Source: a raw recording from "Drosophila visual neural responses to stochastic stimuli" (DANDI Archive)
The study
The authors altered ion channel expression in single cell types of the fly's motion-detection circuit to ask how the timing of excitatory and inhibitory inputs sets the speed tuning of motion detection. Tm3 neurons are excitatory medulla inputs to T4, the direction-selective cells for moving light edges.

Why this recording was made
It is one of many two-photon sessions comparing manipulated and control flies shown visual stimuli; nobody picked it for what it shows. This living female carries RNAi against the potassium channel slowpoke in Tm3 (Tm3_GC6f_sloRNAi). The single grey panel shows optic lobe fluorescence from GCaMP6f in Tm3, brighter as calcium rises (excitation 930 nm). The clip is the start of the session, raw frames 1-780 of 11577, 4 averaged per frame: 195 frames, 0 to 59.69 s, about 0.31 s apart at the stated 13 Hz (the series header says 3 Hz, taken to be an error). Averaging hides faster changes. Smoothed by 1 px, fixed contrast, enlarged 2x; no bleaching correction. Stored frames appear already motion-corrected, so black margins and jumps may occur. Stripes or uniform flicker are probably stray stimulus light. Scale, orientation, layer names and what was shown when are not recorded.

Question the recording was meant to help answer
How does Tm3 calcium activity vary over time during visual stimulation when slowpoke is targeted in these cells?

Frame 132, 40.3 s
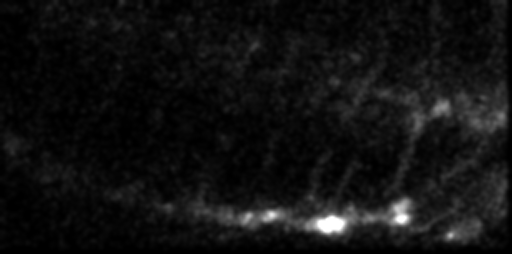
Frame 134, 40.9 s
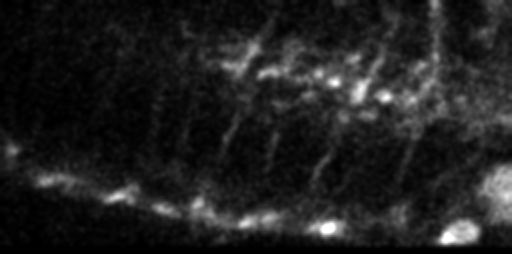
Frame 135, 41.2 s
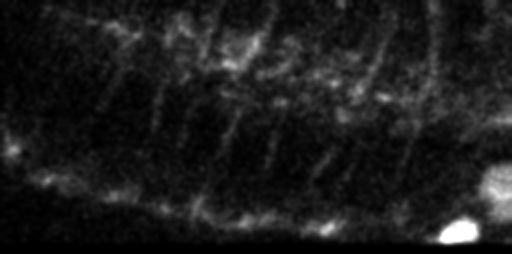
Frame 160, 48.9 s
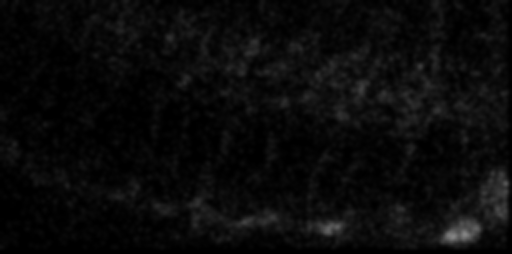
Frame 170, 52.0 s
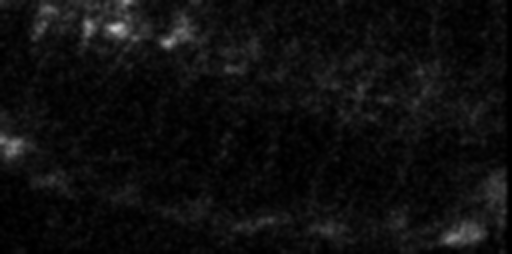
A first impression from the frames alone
Arbor-terminal order differs among three sweeps, including two that travel the same way. Seen: terminals lead arbors in the first sweep (toward the far end) and trail them in the second (toward the band's end). In the third, which again starts at the far end, terminals are active well toward the centre at 59.7 s while bright arbors remain near the far end. A fixed tilt of the plane plus one axis of motion would give one lag for sweeps 2 and 3, so it cannot explain the third by itself. A fixed conduction delay also fails, because the sign changes. Inference: the arbors and terminals in this plane may sample points separated in two dimensions of visual space, so the lag reports the orientation or direction of the stimulus. A different focal tilt, or a stimulus that is not a simple bar, could also do this. The third event is cut off by the end of the clip.

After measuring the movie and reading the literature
Visual sweep timing suggests a tilted neural map
As three waves of activity crossed one fly's visual brain, the relative timing of input branches and output endings changed each time, which is what a slice cut obliquely through a map of the visual scene would show if something moved past in different directions.

Three limits come first. This is one fly with one wave of each kind; the third wave is cut off after three frames; and no stimulus log, plane tilt or source paper could be read.

Tm3 neurons carry signals about brightening from outer input arbors to terminals deep in the medulla, and neighbouring cells look at neighbouring points of the scene. After a series of synchronous flashes, three waves of activity travel along both bands.

Seen: in the first wave terminals lead arbors in 7 of 7 pairs at the same image position, by 0.50 s; in the second, running the other way, they trail in 7 of 7, by 0.33 s. Allowing for slanted axons shrinks both lags but changes no sign. The third wave starts at the same end as the second, yet the timing differs. Comparing each site with itself removes the need to match arbors to terminals: the step from second to third wave is longer for arbors than for terminals in 16 of 16 cross pairs, by 1.0-1.2 frames or about 0.3 s, whatever threshold or amplitude is assumed (0.9-1.2 frames). Whether terminals actually lead in the third wave is less sure: 0 of 3 pairs at the same position, 3 of 3 with a 50 px slant. Drift, repeated frames, saturation and frame averaging do not explain the shift.

The first two waves are mirror images in time to about 0.1 frame, leaving a common terminal lead of 0.29 frame, close to the 0.2 frame in synchronous flashes. Most of the lag therefore depends on direction. Motion along one axis cannot give the third wave at any speed, since 8 of 20 arbor-terminal pairs come in the wrong order. The direction of the onset gradient in the image turns by 42 degrees between second and third waves, range 31-51.

Inferred, at about 0.8: the optical section cuts obliquely through a two-dimensional retinotopic map, and the third stimulus moved along a different axis. An unusual stimulus shape is the main rival. One result does not fit neatly: axon segments fall between arbor and terminal times in 12 of 12 cases in the first wave but only 5 of 12 in the second.

None of five other movies showed a sweep, so neither repetition nor an effect of slowpoke RNAi can be tested. The nearest paper opened, PMC12488493, sets out the map between eye and medulla columns. What remains is its appearance in the timing of one Tm3 movie, and a caution: delays between arbors and terminals measured with moving stimuli should be checked in opposite and orthogonal directions.

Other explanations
1. A fixed conduction or calcium delay as the main cause, about 0.02: it cannot change sign. The part common to S1 and S2 is -0.29 frame, about 0.09 s, near the 0.2-frame flash lead.
2. One axis with a different speed in S3, about 0.04: 8 of 20 arbor-terminal pairs are in the wrong order for any speed.
3. S3 is a different kind of stimulus (curved, tapered, several bars), about 0.10: not excluded; it would still need two-dimensional sampling by the plane.
4. Plane drift, motion correction or retinal movement, about 0.03: the scene is unchanged and a moving retina would shift both bands together (inference).
5. Displaced receptive fields of arbor and terminal in single Tm3 cells, about 0.06: the smooth gradient across the image favours tilt, but the axon result in S2 (5 of 12) means a smooth change with depth is not established.
6. A slowpoke RNAi effect: untested, as no control sweeps exist.
Could the data processing have made it? Averaging 4 raw frames (0.31 s) coarsens times but acts on both bands alike. Line-scan delay is under one raw frame (0.08 s) and has the same sign in every sweep, so it may add to the common lead but cannot reverse an order. A single optical section through a three-dimensional map is the explanation itself. The excerpt cuts off S3 and so selects early sites.

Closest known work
Nearest: PMC12488493 (opened at passages) maps medulla columns onto ommatidial viewing directions, states that L1 and Mi1 preserve retinotopy, and uses Mi1 to carry coordinates from distal layers to M10. Same: a two-dimensional map through depth. Differs: anatomy, no Tm3 calcium timing. What is left as new is only the timing readout in one Tm3 movie, with order depending on sweep.
PMC13211874 (opened at passages): T4/T5 sessions always start with edges moving in four directions. Same: a kind of opening stimulus that could produce such sweeps. Differs: other cells, no arbor-terminal timing.
PMC5435463 (opened at passages): Tm3-Mi1 field-centre offsets, neither confirmed nor refuted. Differs: between cell types.
PMC8371135 (opened at passages): receptive fields from horizontal and vertical bars in Tm9, Tm4 and others. Differs: no arbor-terminal timing.

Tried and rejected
Column shifts of 0, 25, 50 and 75 px: signs of S1 and S2 unchanged, but the sign of S3 changes between 0 and 25 px, so its absolute order is not claimed.
One axis at any speed for S3: 8 of 20 pairs in the wrong order.
Fixed delay: rejected by the sign change.
Different S3 amplitude: difference stays 0.90-1.17 frames.
Drift, duplicates and saturation: not enough.
Axon segments as a steady depth gradient: held in S1 (12 of 12), not in S2 (5 of 12).
The earlier gradient comparison used different thresholds for S2 and S3; it was repeated with one threshold.
Sweeps in five other movies: none found.

